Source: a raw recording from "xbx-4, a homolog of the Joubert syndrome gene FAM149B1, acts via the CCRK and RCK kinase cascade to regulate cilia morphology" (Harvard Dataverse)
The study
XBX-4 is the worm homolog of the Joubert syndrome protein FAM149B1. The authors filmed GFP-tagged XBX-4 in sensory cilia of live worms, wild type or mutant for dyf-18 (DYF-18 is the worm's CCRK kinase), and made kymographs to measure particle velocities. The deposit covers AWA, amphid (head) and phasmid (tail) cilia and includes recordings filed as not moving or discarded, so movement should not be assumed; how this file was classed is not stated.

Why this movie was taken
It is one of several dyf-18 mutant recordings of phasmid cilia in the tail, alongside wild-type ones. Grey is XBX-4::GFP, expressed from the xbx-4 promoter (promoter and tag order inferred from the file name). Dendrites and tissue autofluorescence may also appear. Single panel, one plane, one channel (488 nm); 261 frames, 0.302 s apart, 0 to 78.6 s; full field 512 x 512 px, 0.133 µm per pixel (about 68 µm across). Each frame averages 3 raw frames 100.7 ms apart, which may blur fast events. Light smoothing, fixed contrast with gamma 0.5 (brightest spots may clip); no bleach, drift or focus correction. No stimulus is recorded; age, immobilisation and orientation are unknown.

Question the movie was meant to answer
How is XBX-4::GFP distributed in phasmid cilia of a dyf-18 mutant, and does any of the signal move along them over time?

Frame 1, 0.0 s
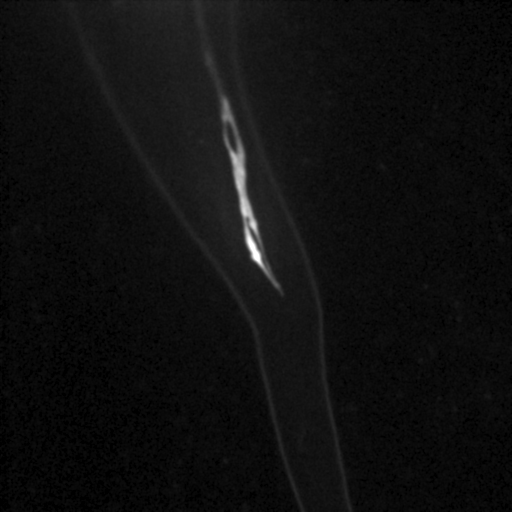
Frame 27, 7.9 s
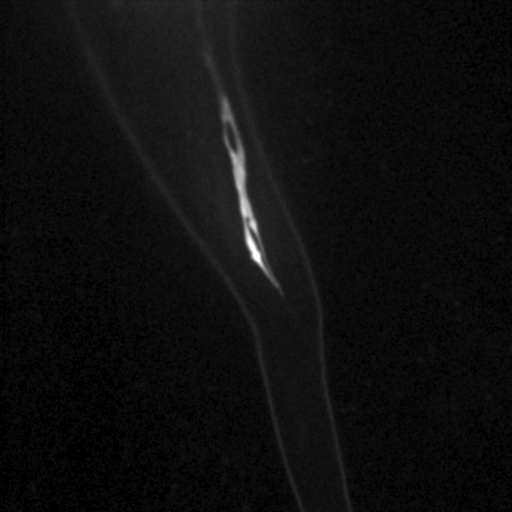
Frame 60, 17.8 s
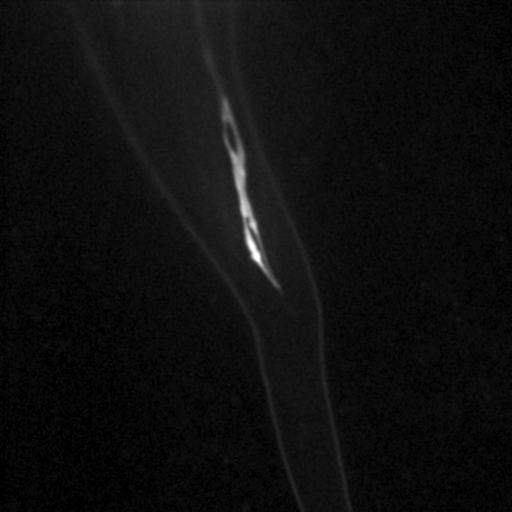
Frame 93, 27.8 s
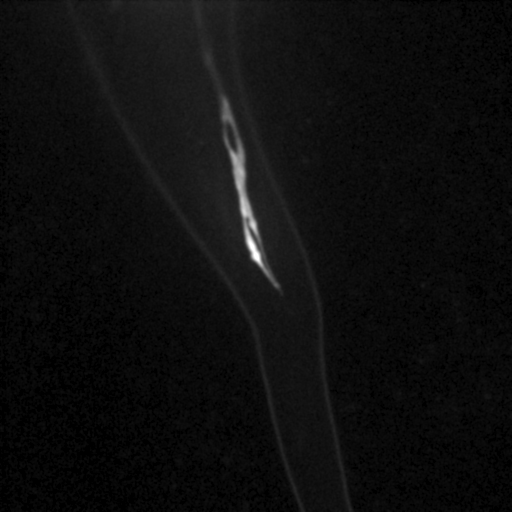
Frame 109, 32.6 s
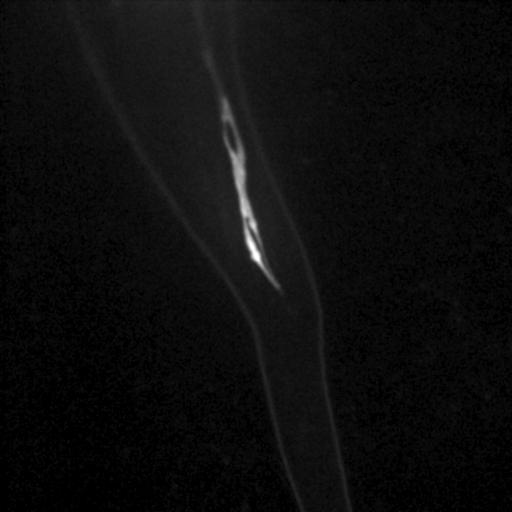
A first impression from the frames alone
XBX-4 patches creep one way toward the tip, several times slower than ordinary IFT. Frames (measured in the notes): patches 10-25% brighter than the strand travel about 5-6 µm tipward at roughly 0.1-0.3 µm/s, while the worm and the strand outline stay put. Known: C. elegans IFT trains usually run at about 0.5-1.3 µm/s. Inference: sustained one-way movement over several micrometres is hard to get from diffusion. It suggests hindered motors, membrane clusters, a travelling swelling, or cargo that rides IFT only part of the time so that its net speed is low. The summary reports tipward streaks of about 0.3-0.5 µm/s in one wild-type worm, so slow movement may belong to XBX-4 itself and be further slowed here. Contrast is low and this is one worm.

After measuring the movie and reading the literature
Slow one-way cargo in one mutant cilium
In one of four mutant recordings, about three bright packets of a Joubert-syndrome-related protein crept toward the tip of a sensory cilium at about 0.15-0.25 micrometres per second, several times slower than published normal ciliary transport; whether the mutation causes this is untested.

What failed or is missing comes first. The slow movement is clear in 1 of 4 dyf-18 movies. No IFT, motor or membrane marker was filmed, so cause and carrier are untested.

What moves. In this dyf-18 tail a thin strand runs from a small swelling to the tapering tip beside a brighter strand. About three packets of XBX-4::GFP, about 1 um long and up to 16-27 percent brighter than the strand, travel tipward at about 0.15-0.25 um/s, the longest tracks over 4-6 um and perhaps faster near the tip. The first reader's observation holds in direction, speed, distance and contrast.

Why it is real. The bands survive without registration and are absent from paths 8 px to either side. Tipward power exceeds baseward 16-fold at 0.1-0.2 um/s; shuffled data do not reproduce it. Both halves of the movie agree. A packet moves only about 0.06 um per averaged frame, so averaging cannot create it. Strand width does not follow brightness overall, but one band is slightly off-axis and wider. A weak faster component remains possible.

How slow. Published worm IFT is 0.75-0.79 um/s in middle segments, 1.2-1.3 in distal ones and 0.55 with kinesin-II alone. In wild type, one bundle of worm 207 moves tipward at 0.4-0.9 um/s; its other bundle is not directional, and worm 206 shows only a weak maximum near 1 um/s in one bundle, not confirmed by cross-correlation. Two worms do not establish the wild-type speed.

Does it repeat? No clear tracks in the other three dyf-18 movies, two of which look like one worm. Synthetic slow packets were recovered in two of three strands tested and one distal strand was lost. 178 gives an ambiguous tipward hint and 173 a weak baseward one.

Reading. Slowed anterograde transport through weak CCRK-RCK signalling is the leading reading at 0.4: DYF-18 potentiates DYF-5, dyf-5 loss reduces retrograde IFT, and a cited title says it slows kinesin-2. A slow or anaesthetised worm (0.3) explains the non-repetition as well or better. Part-time cargo and small swellings stay open. Mammalian ICK loss acts the other way.

Source. The record says XBX-4 velocities in this genotype were quantified, but the paper could not be opened. Nearest opened paper: PMC13428341. What is left as new is one speed in one cilium.

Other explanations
1) Worm-specific slowdown (anaesthesia, energy, age, light) unrelated to genotype: about 0.3. For: 1 of 4 dyf-18 movies. Against: speed the same in both halves, which excludes only progressive decline. Not testable: immobilisation and age unknown. 2) Part-time cargo with low net speed: about 0.13. For: long, few packets. Against: tracks continuous at 0.3 s. Spreading was not properly measured: one packet was 0.8 um at both 45 and 50 s while its contrast fell from 24 to 18 percent, so this is not excluded. 3) Travelling membrane swelling, bead or vesicle: about 0.12. For: starts at a swelling, about 1 um long, one band off-axis with slight widening. Against: width does not follow intensity overall (r 0.12), but swellings below resolution would appear only as brightness. 4) Drift, focus, bright neighbour, noise or frame averaging: under 0.02. Controls in checks. The 0.3 s averaging moves a packet only about 0.06 um, far below its 0.8-1.1 um length, so averaging or sampling cannot create these bands; it could hide faster, fainter trains. Single-plane focus changes would act along the strand at once, not as a travelling band. 5) Strand misoriented, so motion is baseward: under 0.03; orientation is inferred from the tapering tail, without a base marker.

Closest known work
Nearest opened: PMC13428341, opened by passages: dyf-5 loss reduces retrograde IFT and lets IFT machinery and RIC-8 spread to distal phasmid segments. Same: pathway, phasmid cilia, tipward bias. Differs: dyf-5 not dyf-18, not XBX-4, no slow speed seen in the passages read. PMC4171540, opened by passages: reviews dyf-5 uncoupling of kinesin-II and OSM-3; mammalian ICK depletion speeds anterograde IFT, opposite sign. PMC3112216, opened by passages: normal worm anterograde 0.75-0.79 um/s middle, 1.2-1.3 distal, 0.55 with kinesin-II alone. PMC9300729, opened by passages: OCR-2 diffusion plus some IFT in phasmids. PMC9391949, opened: dyf-18/dyf-5 epistasis, no velocities. PMC13126320, opened by passages: xbx-4 behaviour, no transport found. PMC8492061 and PMC11217292, opened by passages: ciliary vesicles and dyf-5 as suppressor of hyperactive OSM-3. Not opened: Burghoorn 2007 (PMC1855366), known only by title, probably the closest: DYF-5 mutation reduces kinesin-2 speed. Left as new: only the measured XBX-4 speed of 0.15-0.25 um/s in one dyf-18 cilium, and that only if the authors' table does not hold it.

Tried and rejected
Drift and bright-neighbour leakage: unregistered and offset kymographs. Chance: shuffled nulls. Strand wobble or swelling: width and centroid, rejected as the general cause but one off-axis band remains. Fast IFT in the same strand: not evident, not excluded below about 12 percent contrast. Peaks at 1-1.6 um/s in other movies occur in both directions, probably whole-strand flicker or alignment jumps, so directional asymmetry plus visible tracks was required. The steps in the first registered kymographs of the dense and proximal strands come from registration jumps; smoothed registration was used after. First run on other movies failed and was redone. Apparent baseward tracks in wt_207 are tipward once the tail outline is read.

